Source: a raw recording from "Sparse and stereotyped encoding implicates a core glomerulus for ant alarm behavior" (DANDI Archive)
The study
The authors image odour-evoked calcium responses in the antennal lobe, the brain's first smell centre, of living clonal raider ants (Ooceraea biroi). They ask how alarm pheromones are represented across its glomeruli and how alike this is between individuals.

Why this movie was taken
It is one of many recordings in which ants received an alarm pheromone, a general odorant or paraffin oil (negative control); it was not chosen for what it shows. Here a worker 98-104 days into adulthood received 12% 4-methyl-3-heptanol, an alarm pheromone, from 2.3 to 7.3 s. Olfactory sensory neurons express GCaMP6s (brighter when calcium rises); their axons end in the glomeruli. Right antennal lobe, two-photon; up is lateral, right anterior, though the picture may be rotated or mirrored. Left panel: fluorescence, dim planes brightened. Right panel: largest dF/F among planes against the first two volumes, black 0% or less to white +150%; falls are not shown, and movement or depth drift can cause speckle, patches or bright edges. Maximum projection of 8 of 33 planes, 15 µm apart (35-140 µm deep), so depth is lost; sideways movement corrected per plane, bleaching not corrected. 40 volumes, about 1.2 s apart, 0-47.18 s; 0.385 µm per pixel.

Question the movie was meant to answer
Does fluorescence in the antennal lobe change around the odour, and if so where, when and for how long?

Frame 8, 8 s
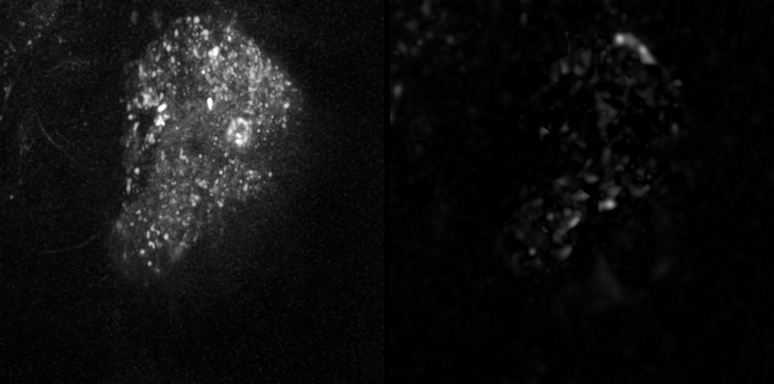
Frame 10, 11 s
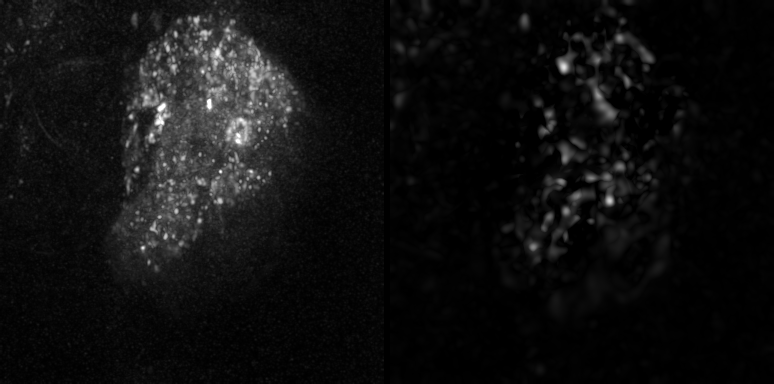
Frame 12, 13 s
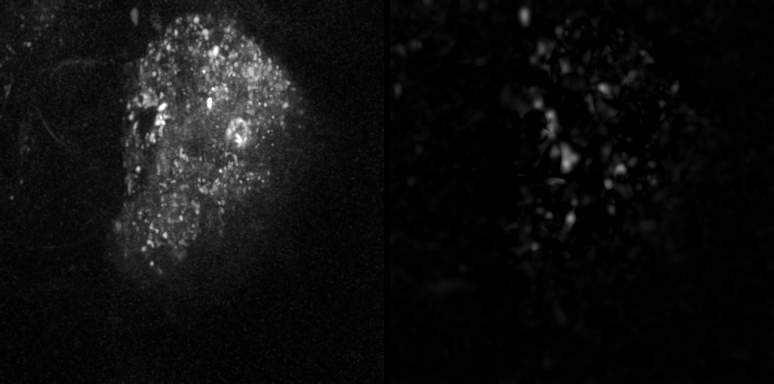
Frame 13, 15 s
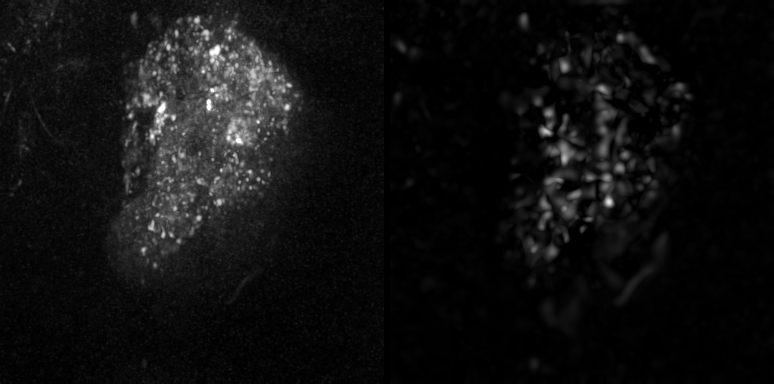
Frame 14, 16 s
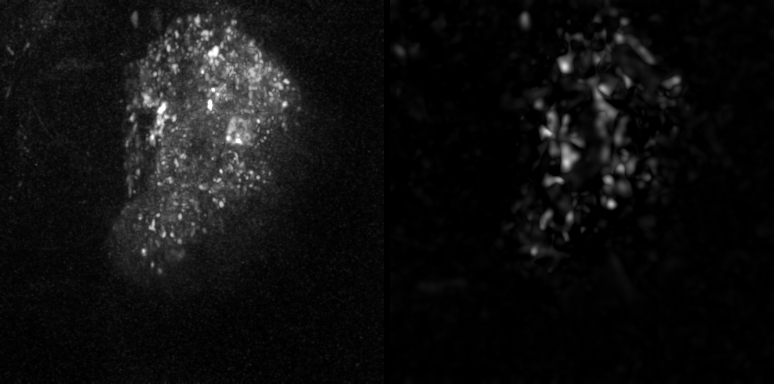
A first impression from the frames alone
Sensory terminals beside the ring show a late, single-peaked rise and a slow fade, mostly after the odour ended. The frames show a fixed compact spot that rises from about 8 s, stands out at 18-19 s, stays visible through many reversals of the surrounding patches and is near baseline by 47 s. GCaMP6s decay alone is too fast for a fade of over 20 s, so calcium would have to keep entering or clear slowly. Late odour arrival, receptor after-response, release from presynaptic inhibition or an alarm-state signal are all possible (inference). The 19 s peak fell in a volume with its own displacement, and the spot dipped at 34 s, so movement adds to it.

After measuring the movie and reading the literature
Slow smell response beside ring fits ordinary kinetics
A small spot in one ant's smell centre brightens late and fades slowly after an alarm odour, and does so in two of this ant's three recordings, but its timing resembles ordinary odour responses in this preparation and movement makes its exact shape uncertain.

Three tests this claim needs could not be run: paraffin oil in this ant, depth registration of the raw planes, and odour timing at the antenna. The only repeat of the same odour in the same ant shows no hump; its site steps up early and stays up. The conclusion is therefore narrow.

Most of what lights up in this recording looks like movement: patches switch on and off together. One spot beside the ring behaves differently. It is nearly flat during the odour, crosses threshold at 9.7 s, plateaus near 50%, reaches 123% in one volume at 19.4 s and fades to 8% by 47 s. It also rises in the fluorescence panel relative to tissue around it.

Two things suggest calcium rather than drift alone. When the lobe swings back toward its starting appearance at 18-19 s, other patches collapse to 17-23% while the spot is brightest. And in this ant's 4-methyl-3-heptanone trial a late hump appears within about 7 px of the same place, a region that ranks first or second in all six time windows tried. Two distant patches in the main movie that hump just as well do not repeat there. The spot thus humps in 2 of 3 recordings of one ant. Against this, surrounding tissue decorrelates during the long tail, the 19 s peak is in a displaced volume, and the heptanone fall coincides with a depth jump. A maximum projection of eight widely spaced planes could have shaped the hump. A movement regression that seemed to explain 71% of it explains shifted copies of the trace nearly as well, so it says nothing.

Is the timing special? In a steadier movie of one other ant, a crescent-shaped response to the same odour starts at 8.5-9.7 s, peaks at 12-13 s and decays with a time constant of 14-22 s. Late rise with slow fall appears in 2 of 5 other movies, late onset alone in 3 of 5. The laboratory's later paper, PMC11265976, sets its baseline at frames 1-5, peak at 9-14 and response area at 6-40, and states a 3 s valve delay. The reader's argument that calcium must keep entering assumes the odour left at 7.3 s, which was not measured.

I conclude that the hump is there. An ordinary odour response distorted by movement is most likely (65%), movement alone is a serious rival (24%), and special slow physiology is not needed (5%). Cause and glomerular identity are untested, and the source paper could not be opened.

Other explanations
1. Mostly depth drift or deformation: 24%. For: displaced f17, decorrelated surroundings, no hump in 1 of 2 same-ant trials, and the heptanone trial's fall coincides with a depth jump. Against: bright when the lobe returns toward baseline depth; core rises over annulus in the raw panel; same place in the heptanone trial; distant patches do not repeat. Axial movement recurring after each odour puff could mimic a same-place repeat and is not excluded.
2. Special slow physiology (receptor after-response, release from presynaptic inhibition, alarm-state signal): 5%. For: the fade is slower than GCaMP6s decay is usually taken to be (established knowledge). Against: unnecessary, since tau 14-22 s also occurs in a steadier movie and odour dwell is unmeasured.
3. Spontaneous event: 6%. For: rec_15998106, a steady movie, has a sharp event at (236,105) starting about 25 s, tau 8 s, long after the odour. Against: onsets of 8.5-10.9 s in four movies including this one, three of them chosen because they rose late.

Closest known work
Nearest, opened: PMC11265976. Same: species, indicator, lab, odours, sparse alarm-pheromone glomeruli, analysis windows implying late and long responses, trials excluded for motion, and one slower decline (PGb, 3-hexanone, old ants). Differs: 3% and 48% odour, 2-week and 2-month ants plus published 90-day data, averages. New here: only a single-site, single-ant example at 12%, with its movement limits. PMC5960692, opened: fly sensory axons often give off or prolonged responses (medians 44% and 27%) after near-rectangular odour pulses; most positive responses fall quickly after offset and reach baseline within the 20 s recording. Differs: fly, other odours. PMC4994068, abstract only: sustained peripheral responses shaped by presynaptic GABA in flies. PMC13733831, opening only: spontaneous activity in developing ant sensory neurons.

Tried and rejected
Bleaching or display scaling as sole cause: rejected, the core rises relative to an annulus that falls about 23%. The maximum over 8 planes 15 µm apart, taken against two baseline volumes, can create bright patches when tissue moves in depth and probably made many of those seen here; it could have shaped this hump and is not fully excluded. The fluorescence panel is also a maximum projection, so it is not an independent control.
Regression on remote image components: tried, then rejected as a test, because it explains shifted copies about as well. In the two clean-response sites of rec_15991770 six components explained 46% and 54%, also within chance.
Ring dimming by about 35%: not interpreted, drift or bleaching suffices.
Identity with PGb or PGa: unproven; a response to the ketone argues against PGa, which does not respond to it.
The hump test was written after seeing the spot, and sites in other ants were picked as late risers, so these counts support but do not blindly test the claim.

